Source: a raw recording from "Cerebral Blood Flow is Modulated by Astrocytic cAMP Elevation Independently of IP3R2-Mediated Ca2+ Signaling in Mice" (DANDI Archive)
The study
The authors ask whether raising cAMP in mouse cortical astrocytes changes blood vessel diameter, and whether this needs calcium release through IP3R2. bPAC, a bacterial enzyme that makes cAMP under blue light, is expressed in astrocytes by AAV.

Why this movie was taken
It is one of many one-photon recordings of bPAC and control mice given blue-light pulses, made to compare vessel behaviour; it was not chosen for what it shows. The mouse is a 12-week-old male under ketamine-xylazine; the metadata name an Itpr2 (IP3R2) mutant strain, but the caption does not say whether this animal is a knockout. Somatosensory cortex is seen from above. Left: albumin-mScarlet fluorescence (blood plasma; surface vessels bright). Right: smoothed change from the first 18 s, grey none, white +5%, black -5%; bright lines along both walls mean widening, dark lines narrowing, one of each movement. Blue light is on from 18.9 to 19.9 s; dimming then is light leak. The clip runs 0 to 119.2 s, 0.8 s per frame (four raw frames averaged), excerpted from a longer recording. Sideways shifts and broad brightness changes were corrected. Scale not recorded. Neither cAMP nor calcium is imaged.

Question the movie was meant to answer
Does vessel diameter change after the blue-light pulse, and if so where, when and in which direction?

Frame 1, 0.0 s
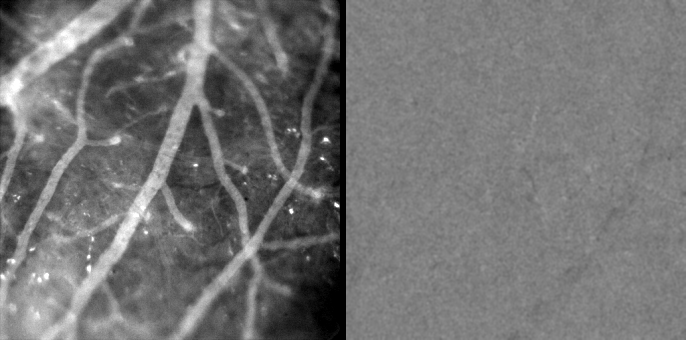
The mouse's surface cortical vessels carry albumin-mScarlet in their plasma, so the fluorescent columns show the lumen, not the wall. A central trunk forks, neighbouring vessels meet or cross it, and several short side branches end bluntly in a bright tip, probably where they dive into the cortex. Arteries and veins are not labelled, so I cannot yet assign them with confidence.

Arterial diameter is normally set by tone in ringed smooth muscle: calcium-driven myosin contraction narrows the lumen, while relaxation widens it. Veins have little muscle and change less. Below the surface, astrocyte endfeet wrap penetrating vessels and capillaries, and astrocytes also form the glia limitans under the pial vessels, so they can release signals that reach muscle cells. This is a bPAC mouse, so the blue pulse should make its astrocytes produce cAMP, although expression in this field is not shown; whether any vessel response needs IP3R2 calcium release cannot be settled from this animal alone, because its Itpr2 genotype is not given.

Before light, the vessels are at their resting calibre under ketamine-xylazine. The change map is almost uniformly grey, including in the close-up, with no paired lines along vessel walls, so no vessel departs clearly from its baseline average. Slow vasomotion could still appear later in this baseline.

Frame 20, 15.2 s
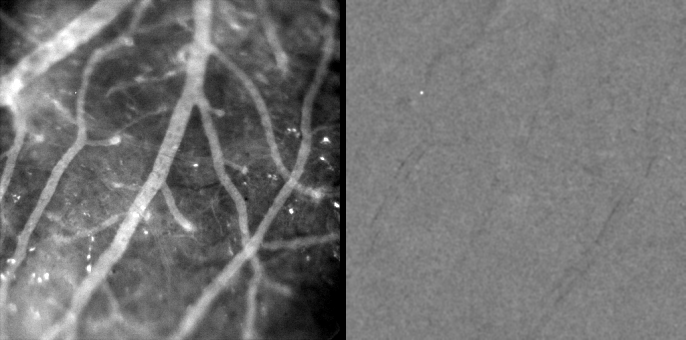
Before any blue light, two of the surface vessels change tone slightly by themselves and together: the left forked vessel and the long oblique vessel on the right. Both widen by 2–3% at 4.8–6.4 s, with faint bright wall lines, return to rest by 8.0 s, widen briefly again at 10.4 s, mainly on the right, and narrow by about 2% at 12.8–15.2 s, when faint dark lines replace the bright ones. Both walls move outward and then inward in each vessel, although one wall often shows better, so this is a change of lumen and not a sideways shift of the tissue.

This fits weak spontaneous vasomotion, in which smooth muscle calcium and contraction drift slowly, although the interval is too short to show a rhythm. In other mouse cortex, arterioles swing by about 3–5% near 0.1 Hz while venules hardly move (PMC10942987). The central trunk changes by less than 1%. I would guess that the two active vessels are arterial and the trunk venous. Any response to light must exceed this resting drift of about 5% from widest to narrowest.

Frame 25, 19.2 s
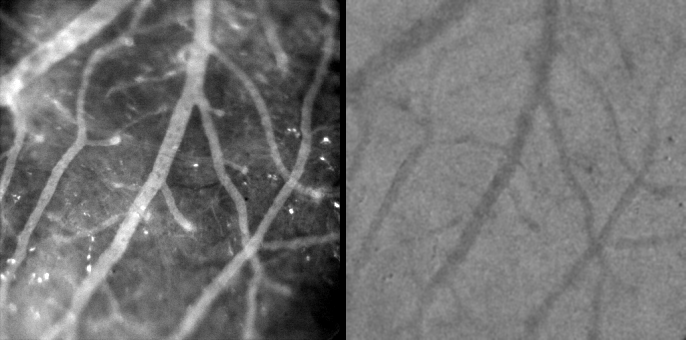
The vessels have not yet visibly responded to light. The slight narrowing of the left and right vessels had mostly faded by 16.0 s and was gone by 16.8 s, so they were back near resting calibre before the pulse. The faint brightening near the central trunk at 17.6–18.4 s is not paired along its walls, so it gives no sign of a change in venous tone and more probably reflects passing variation in its blood content.

At 19.2 s, with the blue light on, all the larger vessels darken across their full width within one frame, with no paired wall lines. This is the light leak, not constriction: smooth muscle would move the walls, and arteries and veins would hardly act in unison so fast. Leaked light probably adds less signal over blood, where haemoglobin absorbs it, than over tissue.

The bPAC-expressing astrocytes should now be starting to make cAMP, unseen. Any effect on muscle tone must be judged after the light goes off.

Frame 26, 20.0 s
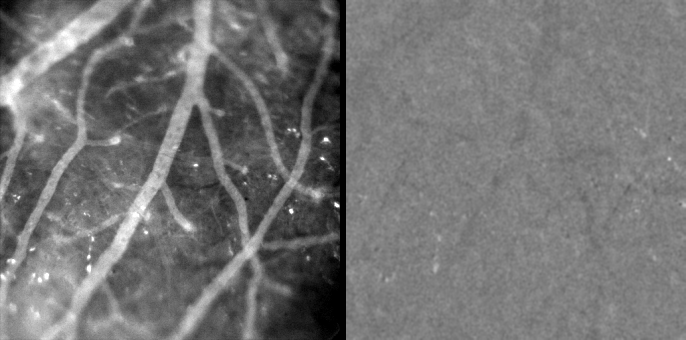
The vessels are still at resting calibre just after the pulse. Once the blue light goes off, the full-width darkening almost disappears within one frame, and no paired wall lines replace it. This supports the light-leak reading: contracted smooth muscle would not let every artery and vein recover together in under a second. The faint darkening left in parts of the central trunk is patchy and lies within the lumen, so it does not show narrowing. A faint dark line along the right oblique vessel is one-sided and no stronger than the resting drift.

A quiet vessel bed this early does not rule out a response. In other work, bPAC stays active for seconds to tens of seconds after light, so astrocytes expressing it could still be making cAMP here. Any signal must then build up, reach the muscle and change its tone, which probably takes seconds.

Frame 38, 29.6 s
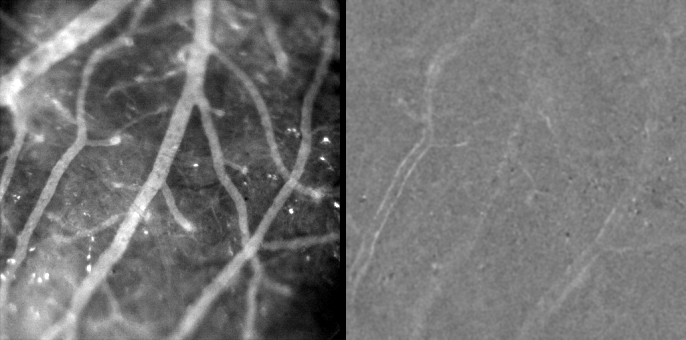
Both probable arteries are now dilating. At 24.0 s, about 5 s after the pulse began, the left forked vessel and the right oblique vessel widen together by 3–4%, with paired bright lines. One short stretch of the left lower limb opens furthest, by about 8%, and stays wide through 26.4 s, while the right vessel falls back almost to rest by 25.6 s and the rest of the left vessel to about 2%. From 27.2 to 28.0 s the whole left vessel then widens nearly in step, above and below the fork, reaching about 6% on its lower limb by 29.6 s, and the right vessel reopens by about 3%. The blunt side branch, probably a penetrating arteriole, shows a line too. The central trunk brightens only in patches and widens by less than 1%, which strengthens my guess that it is venous.

Smooth muscle is probably relaxing. No front travels outward from the early stretch at this frame rate, so a locally more sensitive segment inside a shared relaxation fits better than slow spread along the wall. Astrocyte cAMP could be the trigger, but blue light alone can relax arteriolar muscle and leave veins unchanged in naive mice (PMC5290324), and a larger spontaneous swing remains possible.

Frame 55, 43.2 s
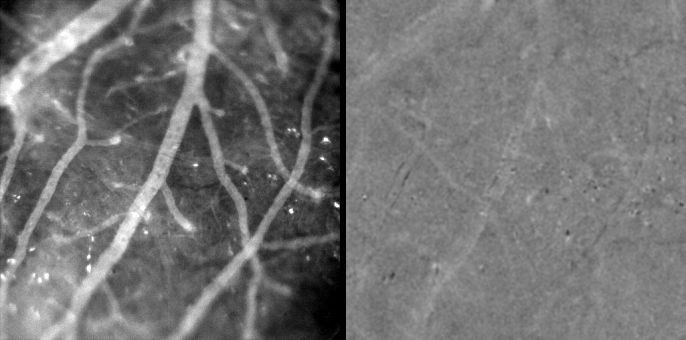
The two probable arteries hold their dilation until 41.6 s, then lose it abruptly and together. The left lower limb averages about 6% wider than baseline and reaches its widest, about 8%, at 41.6 s. The right oblique vessel averages 2–4% and also peaks then, at 5–6%, with both walls moving outward. By 32.0 s the blunt side branch is outlined along both walls, and it widens by about 5%, so it probably takes part as a penetrating arteriole. The central trunk brightens patchily and widens by only about 1%.

Between 41.6 and 43.2 s both vessels fall to about 2% below resting calibre, with paired dark lines on a short piece of the left lower limb. Both walls move inward, with no matching tissue shift or loss of focus. Smooth muscle has probably re-contracted: a fall this quick is hard to explain by the slow decline of a cAMP signal alone, and fits a vasomotion swing superimposed on the lowered tone. The light's role remains unresolved; one frame cannot show whether constriction will last.

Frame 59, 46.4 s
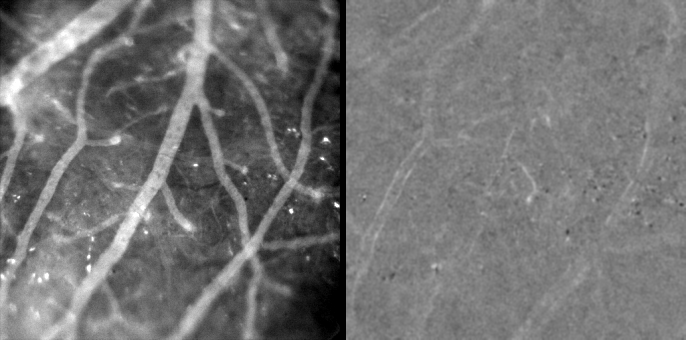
The left forked vessel and the right oblique vessel widen again, together, after about 2.4 s near resting calibre. The slight narrowing at 43.2 s is gone by 44.0 s, so it was not the start of a lasting constriction. At 46.4 s paired bright lines return along most of the left lower limb, now about 4% wider than baseline, with fainter lines on its side branch, and along the right vessel, about 2–3% wider. A thin vessel beside the central trunk also brightens as a single line, as it did for a moment before the light, probably from a passing change in plasma content. The trunk stays within about 1% of its resting width.

Re-opening as fast as the preceding closure, in two separate vessels, fits a vasomotion swing in which smooth muscle alternately contracts and relaxes. A transient in arterial pressure stretching both walls is also possible. Single heartbeats or breaths are poor explanations, because they are too fast for a calibre that stays near rest for about 2.4 s of averaged frames. There is no focus change or tissue shift to mimic it. So far this widening rests on one frame.

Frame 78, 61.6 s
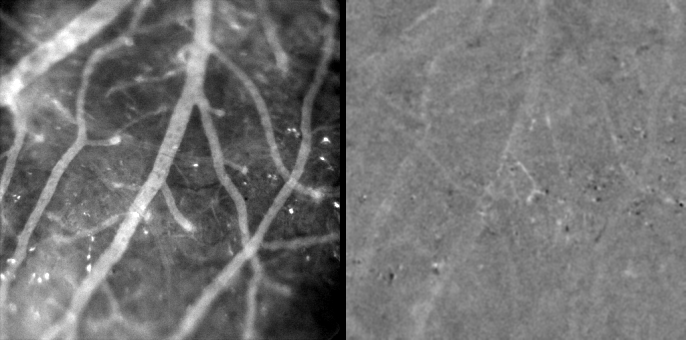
The left forked vessel and the right oblique vessel keep swinging together between a wider and a near-resting lumen, rather than settling into a steady dilation. The widening that began at 46.4 s peaks at 47.2 s, when the left lower limb is 6–7% and the right vessel 4–5% above baseline, and lasts until 49.6 s. By 51.2 s it has largely gone. The left limb then stays about 2% wide through 56.8 s, both vessels widen again at 58.4–60.0 s, by about 5% on the left and 2–3% or more on the right, and both have mostly lapsed by 61.6 s. No sustained constriction appears.

Swings of this size, lasting seconds and about 12 s from peak to peak, fit arteriolar vasomotion, which in other mouse cortex runs near 0.1 Hz (PMC10942987). Shared timing suggests a common drive, such as coordinated smooth muscle activity or slow arterial pressure changes; two swings are too few to prove a rhythm. A long-lived cAMP signal alone would not readily explain these repeats, though it could lower tone and let the walls swing further.

The trunk still shows patchy lumen brightening without a matching increase in width. Background bleaching can slowly brighten all vessels, so this is not dilation.

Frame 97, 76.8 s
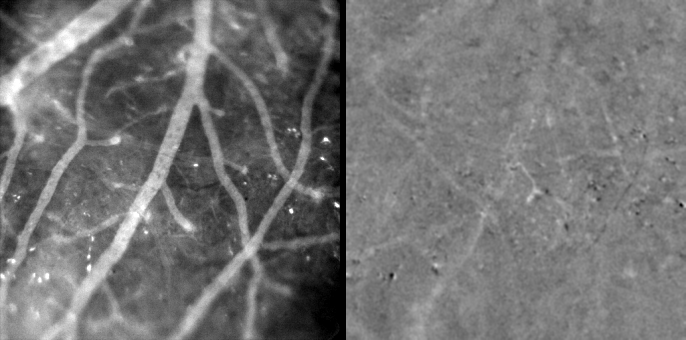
The two probable arteries now pass through one clear cycle, narrowing, widening and returning to rest, before settling near resting calibre. At 64.0–64.8 s the right oblique vessel narrows by about 2–4%, with dark lines along both walls of its middle part, and the left lower limb narrows in step but less, by about 2%. Both then widen together again at 67.2–70.4 s, reaching 4–6% at 68.0 s with paired bright lines along the left lower limb and the right vessel. This is gone by 71.2 s, and both are slightly narrowed at 72.0 s. Faint dark lines then come and go, mainly on the right.

The two vessels move with the same timing in both directions and differ mainly in size. A vasomotion swing around a nearly recovered tone fits better than persistent light-driven relaxation; a pressure change is still possible.

A fine forked vessel beside the trunk stays brighter throughout, and other thin vessels are brighter by 74.4–76.8 s. They have been gaining signal gradually, so slow bleaching of the background probably contributes; more plasma or widening below resolution is also possible.

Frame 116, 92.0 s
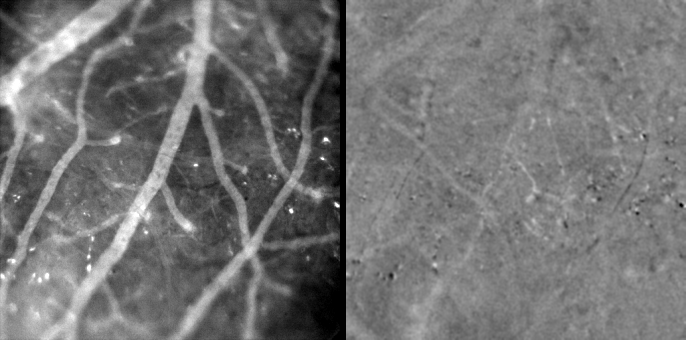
The two probable arteries no longer widen visibly; their tone now hovers between resting calibre and slight narrowing. Both narrow at 81.6 s, by about 2% on the left lower limb and 2–4% on much of the right oblique vessel, with dark lines along both. They return to rest by 84.8 s, then narrow again from 88.0 s, by about 3% on the left and 2% on the right, and stay slightly narrow to 92.0 s. The left lines are paired. The right line is darker on one wall, but both walls of the upper and middle right vessel have moved inward, so this is narrowing and not a tissue shift.

This is at most slightly deeper than the drift before light, and its reversals fit weak vasomotion, with smooth muscle contracting a little around its recovered tone. A mild undershoot after dilation is possible, but sustained constriction is not shown.

The fine forked vessel beside the trunk stays brighter, while a thin vessel reaching the right artery brightens at 87.2–89.6 s and fades by 92.0 s. Its plasma and red-cell content probably fluctuates. The trunk again brightens within its lumen without a matching increase in width, as background bleaching would produce.

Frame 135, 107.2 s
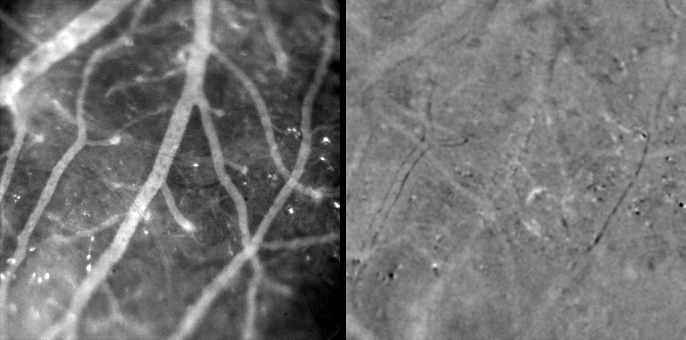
The two probable arteries are now narrowing below their pre-light calibre, and this is the clearest constriction so far. It builds unevenly: the left lower limb is about 2–3% narrow at 92.8–95.2 s, nearly 4% at about 97–98 s, eases at 102.4 s, then reaches 6–7% at 105.6–106.4 s, more than twice the pre-light trough. Paired dark lines then run along much of that limb, and dark edges reach the fork and blunt side branch, while the left vessel above the fork narrows by only about 2%. That branch also took part in the dilation, so smooth muscle along this arterial segment is probably contracting together. The right vessel narrows in step, by about 4–7%. Its dark line looks stronger on one side, but both walls have moved inward.

A slow rise in tone with vasomotion swings on top would explain the uneven build-up. It could be a post-dilation undershoot or follow a change in anaesthesia or pressure; coming about 85 s after the pulse, its link to light or cAMP is uncertain.

The trunk narrows by only about 1%. Fine vessels beside it remain brighter, probably from background bleaching with some change in plasma content.

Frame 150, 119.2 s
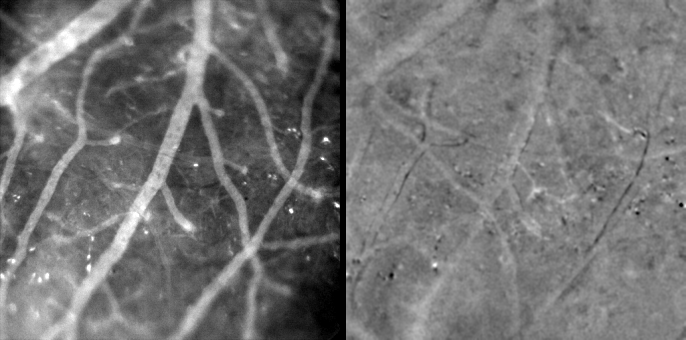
The two probable arteries end the clip slightly narrowed, and their tone is still fluctuating. The narrowing eases to 1–3% at 110.4–112.0 s, returns at 113.6 s, and weakens again on the left at 116.8–117.6 s. At 119.2 s the left lower limb is about 4% and the right vessel about 4–6% below baseline, and the fork and side branch keep dark edges. The wall lines look uneven, but both walls of each vessel lie inward of their baseline position, so smooth muscle probably contracts intermittently around a slightly raised tone. The trunk also gains a one-sided dark edge while its lumen brightens, but its width is down by only about 1%.

Overall, the probable arteries began to dilate about 5 s after the pulse began, peaked at 41.6 s, fell briefly below rest at 43.2 s, re-widened at about 47, 59 and 68 s, then tended to narrow. The early, sustained dilation is the better candidate for a light response; the later swings look like vasomotion. One trial in a bPAC mouse of unknown Itpr2 genotype cannot separate astrocyte cAMP from direct light effects or vasomotion, or test IP3R2.

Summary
Arteriolar smooth muscle sets lumen calibre, and astrocytes can influence it through endfeet and the glia limitans. Plasma albumin-mScarlet marks the lumen here; cAMP, calcium and muscle activity were not imaged. Before light, two probable arteries, the left forked vessel and the right oblique vessel, drifted together by 2–3% either way (4.8–15.2 s) and were back near resting calibre by 16.8 s. During the pulse, vessels darkened across their full width from light leak, then appeared unchanged at 20.0 s. From 24.0 s both arteries widened. From 28 to 41 s the left lower limb averaged about 6% wider, its blunt side branch about 5% and the right vessel 2–4%, with a shared peak at 41.6 s. This was lost by 43.2 s. Both vessels then widened together around 47–50, 58–60 and 67–70 s. From about 80 s their tone fluctuated between resting and narrowed, most clearly at 104.8–107.2 s (about 4–7%). The central trunk, probably a vein, stayed within about 1.5% of its resting width.

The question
Partly answered. Diameter does change after the pulse: both probable arteries begin to dilate about 5 s after light onset (24.0 s), most strongly along the left lower limb and side branch, and stay wide until 41.6 s. Paired bright lines support this, both walls move outward, and the probable veins hardly change. The late shift is toward narrowing, with both walls moving inward on each artery; its link to the pulse is uncertain. The dilation outlasts and exceeds the pre-light drift. A second recording of the same mouse, in another field, shows a similar arterial widening a few seconds after the pulse. Two recordings from the control group, with 1 s and 3 s pulses, show none of comparable size, and two other bPAC mice are mixed, with late local widening in one and little in the other. This favours a light response over chance, but the sample is too small to separate astrocyte cAMP from direct photodilation, which occurs in naive mice (PMC5290324). The mouse's Itpr2 genotype is not given, so IP3R2 dependence cannot be judged.

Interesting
1. The separate arteries moved together throughout, before and after light, with peaks at about 41.6, 47, 59 and 68 s. Their size and pace fit vasomotion, which runs near 0.1 Hz in other mouse cortex (PMC10942987); shared arterial pressure could also drive it. Steady focus and negligible tissue shift argue against artefact. Confidence is high for shared timing, low for cause. Longer baselines with blood pressure and breathing recorded would test it.

2. At 24.0 s one short stretch of the left lower limb opened by about 8% while the rest of both arteries opened by 3–4%; the whole left vessel then widened nearly in step at 27–28 s. No travelling front was resolved, so locally uneven sensitivity is more likely than slow conduction; fast conduction through endothelial gap junctions is not excluded. Confidence is high for the local start, low for cause. Faster diameter profiles, repeated with focal light and gap-junction block, would distinguish them.

3. Fine vessels brightened gradually by about 1–2% from roughly 30 s onward, including a long thin one crossing the left artery and trunk. Slow bleaching of the background can brighten all vessels and is the simplest explanation; more plasma, slight widening or albumin in perivascular spaces is also possible. Confidence is high for brightening, low for meaning. Two-photon depth stacks with red-cell tracking, with and without light, would help.

